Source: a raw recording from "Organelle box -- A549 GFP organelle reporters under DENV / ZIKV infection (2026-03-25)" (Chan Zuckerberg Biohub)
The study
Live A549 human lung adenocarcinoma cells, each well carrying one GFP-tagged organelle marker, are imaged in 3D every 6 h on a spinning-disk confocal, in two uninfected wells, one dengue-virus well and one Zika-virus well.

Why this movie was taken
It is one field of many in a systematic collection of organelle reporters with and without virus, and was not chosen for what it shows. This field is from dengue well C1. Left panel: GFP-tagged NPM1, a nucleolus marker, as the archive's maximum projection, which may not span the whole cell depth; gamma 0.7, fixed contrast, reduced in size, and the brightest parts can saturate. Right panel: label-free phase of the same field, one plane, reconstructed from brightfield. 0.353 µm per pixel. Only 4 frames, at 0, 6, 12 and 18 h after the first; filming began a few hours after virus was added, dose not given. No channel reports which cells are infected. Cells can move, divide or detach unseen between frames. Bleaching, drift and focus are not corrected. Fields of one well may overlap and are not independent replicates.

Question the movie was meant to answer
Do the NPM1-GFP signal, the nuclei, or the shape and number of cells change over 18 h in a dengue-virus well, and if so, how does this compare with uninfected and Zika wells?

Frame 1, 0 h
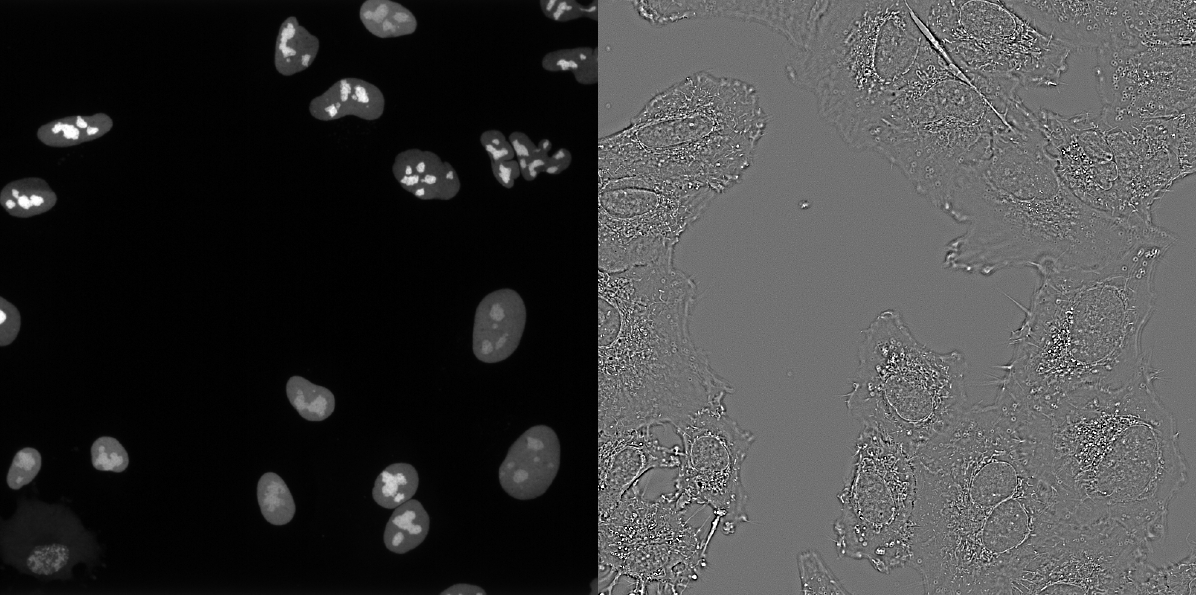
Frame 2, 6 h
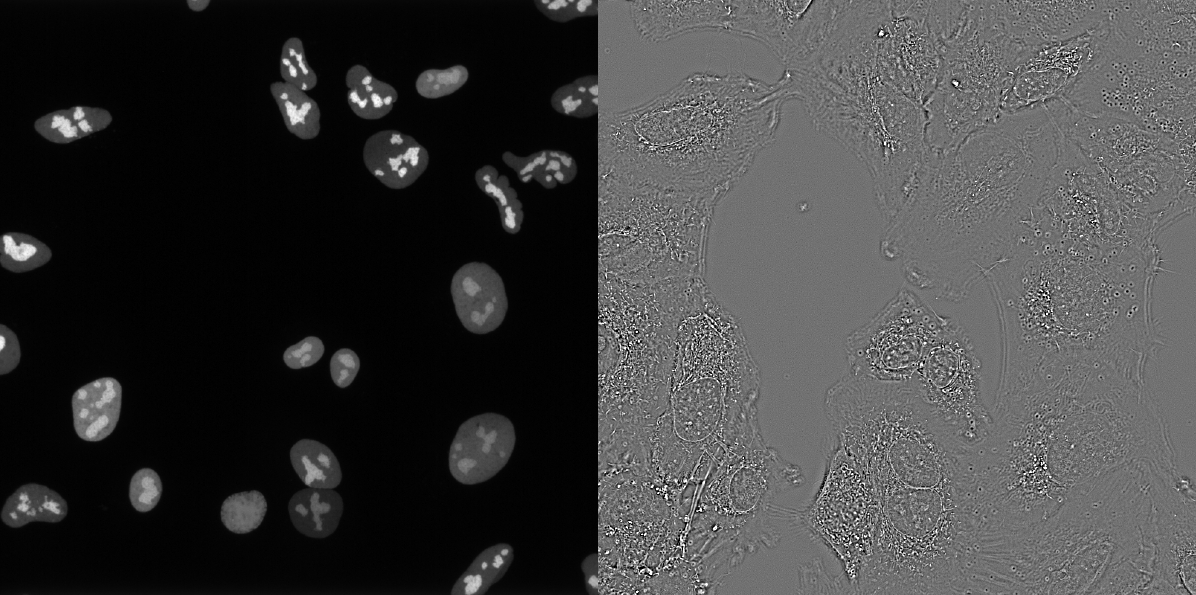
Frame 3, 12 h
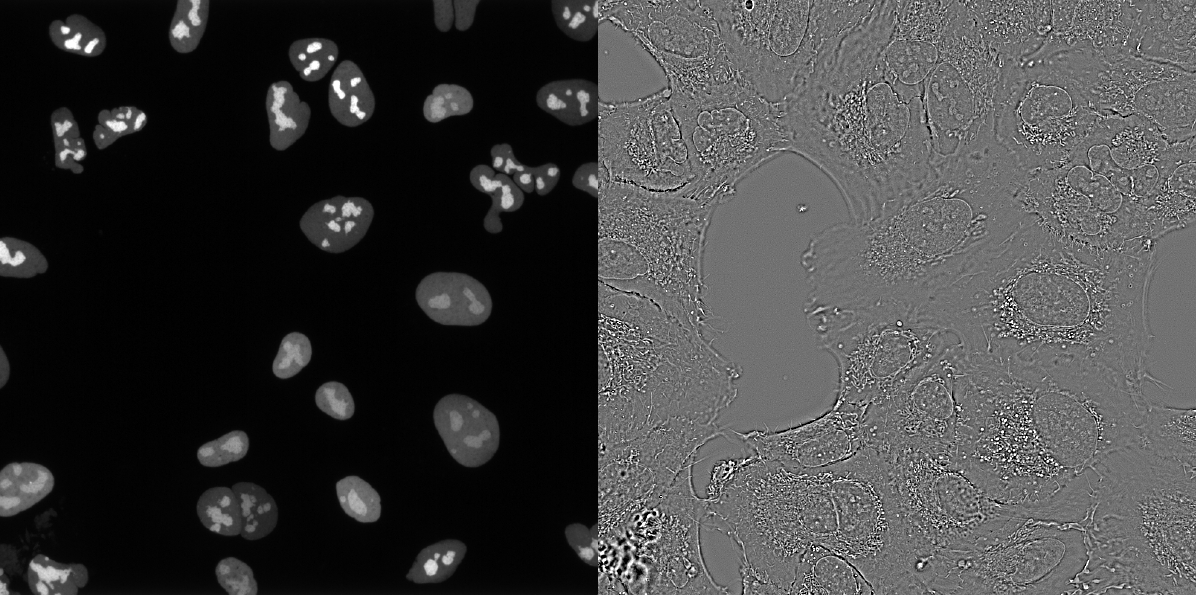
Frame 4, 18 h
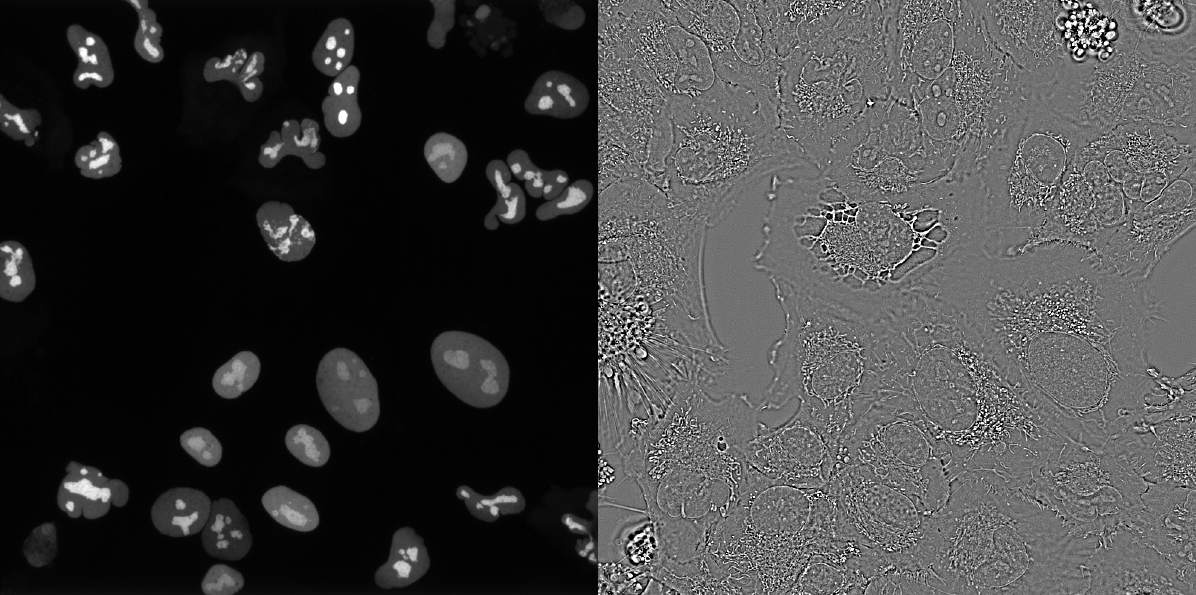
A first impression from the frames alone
Crescent nuclei appear to wrap a rounded granular cytoplasmic zone. Seen: at 18 h two adjacent nuclei are strongly curved and lobed, with their concave side facing a granular area in phase. No clearly matching pair is present at 12 h. Known: flaviviruses remodel the ER next to the nucleus, and Zika can bend nuclei into a bean shape. Inference: a juxtanuclear compartment (replication ER, or a centrosome, Golgi and lysosome cluster) may be pressing on the nucleus. A weak lamina or faulty mitosis is the main alternative, and mild lobing also occurs in uninfected wells.

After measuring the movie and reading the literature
Two curved, lobed nuclei, possibly newborn sisters
Two neighbouring cells in a dengue-virus well have hand-shaped, curved nuclei beside a grainy patch of cytoplasm; they may be recently divided sisters, and nothing measured here shows that a viral compartment is pushing on the nuclei.

What could not be tested comes first: no frame lies between 12 and 18 h, and no channel shows virus, ER, centrosome or lamina. The cause of the nuclear shape is therefore open.

Seen: at 18 h two adjacent cells carry hand-shaped nuclei, with fingers on one side and a smooth bay on the other (2 of 2; solidity 0.81 and 0.80, no saturation). The single-plane phase outlines match, so projection did not create them. Granules fill the bay clearly in the upper cell; in the lower cell the opposite side is equally textured.

The first reader inferred a compartment pressing on the nucleus. A simpler account, which I rate at about 55%, is that the cells are recent sisters. Both hold a faint cytoplasmic haze of NPM1-GFP. Mitotic cells here fill with GFP, and two bridge-linked pairs in uninfected wells keep haze. Three nuclei at this place become four, and the two have nearly equal GFP, 398 and 403. The candidate parent already had a granular cap without being bent, and GFP is not reduced in either bay, which speaks against pressing by a dense mass.

Several measurements speak against sisters. The nuclei are 1919 and 2128 px, nearly the candidate parent's 2171, whereas bridge-linked uninfected daughters measure 656-683 and about 1160 px and are ovoid (4 of 4). They would have to be later and flatter. The bays do not face apart. Two other hazy nuclei at the frame edge are also lobed and have no visible partner, which suits leakage of NPM1 from stressed nuclei; dengue and Zika are reported to damage nuclear pores (abstract only). The lower cell's haze is weak.

Is it viral? Crescents also occur in one of two uninfected fields. Deep concavities at 12 and 18 h number 22 of 104 objects in dengue, 11 of 46 in Zika and 3 of 71 uninfected. These include touching nuclei and repeated cells, from one well per virus, and the early Zika count is already raised. A hazy pair in the Zika field is lobed around a darker zone. This is a lead, not an effect.

The nearest paper I opened reports lobulated nuclei forming at G1 after faulty envelope reassembly. Juxtanuclear flavivirus compartments are known, with no match for nuclear-deformation words in the two papers searched. What is left as new is the sight of one such pair in a dengue well. Dense filming through mitosis with a viral-antigen stain would decide.

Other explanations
1. Viral juxtanuclear ER compartment presses on the nucleus (about 15%). For: such compartments are published; deep concavities are more frequent late in virus wells (dengue 22/104, Zika 11/46, uninfected 3/71); the Zika-well hazy pair flanks a darker round zone. Against: the cap precedes the bend in the candidate parent; GFP is not reduced in either bay (0 of 2); similar crescents exist uninfected; pressing does not explain the fingers on the convex side. Untested: no ER or viral marker.
2. NPM1 leak from damaged pores or stress, without division (about 20%). For: 4 of 4 nuclei with haze in living-looking cells at 18 h in this field are lobed, two of them with no visible partner; the nuclei are large; dengue and Zika NS2B3 damages nucleoporins (PMC7354628, abstract only). Against: the matched pair and the three-to-four count.
3. Crowding, migration or pre-existing A549 lobing (about 10%). For: uninfected cells show it, and the gap closes. Against: does not explain the haze.
4. Virus-altered reassembly after division (compatible with the best explanation; about 15%). For: the Zika-well hazy pair is lobed. Against: two pairs only, and the stage does not match the controls.
5. Projection or overlap artefact (under 5%): see the tried section.

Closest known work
Nearest opened: PMC4350100 (passages). Lobulated nuclei form at G1 after YB-1 knockdown (about 20% of cells) through misplaced microtubules during envelope reassembly. Same: lobing tied to mitotic exit. Differs: knockdown in HeLa-type culture, no virus.
PMC13517270 (opened, passages): Zika replication compartment beside the nucleus, around the centrosome, with ER and Golgi. Differs: Zika, SNB-19 cells; no match for my nuclear-deformation words.
PMC10754076 (opened for words; abstract read): flaviviruses concentrate ER in perinuclear compartments; no match for indentation, crescent or deformation.
PMC10766649 (opened, passages): SUN2 and perinuclear cytoskeletal cages in infection; passages read do not report bent nuclei.
PMC5303270 (opened, no match; abstract read): Zika gives extra centriolar foci and spindle misorientation.
PMC7354628 and PMC7290758: abstracts only (nucleoporin damage; compact Golgi in G1).
Left as new: only that a matched lobed pair with cytoplasmic NPM1-GFP is seen in a dengue well; no cause is shown.

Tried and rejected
Granule-versus-concavity angle: failed its positive control (lower crescent 170°). Its pooled output did not favour virus wells either: under 60° in 47% of concave dengue objects, 54% uninfected, 57% Zika.
Threshold counts: inflated by touching nuclei; I looked at every flagged object, unblinded. Merges occur in all groups, and isolated bent nuclei remain more numerous in virus wells at 12-18 h. No p value, because fields and times are not independent. Early Zika counts (6/37) are already above uninfected (4/55).
Parent from the left-hand group: that group keeps its nuclei, so less likely, not excluded.
GFP exclusion from the bay: not found.
Processing: a maximum projection can flatten folds or stack nuclei and distorts total GFP, so the 1.4-fold sum is weak. It is unlikely to create the shapes, since the single-plane phase outlines follow them. Gamma 0.7 lifts faint haze but does so equally in all cells. No averaging was applied; the 6 h gap can hide or mimic a division.

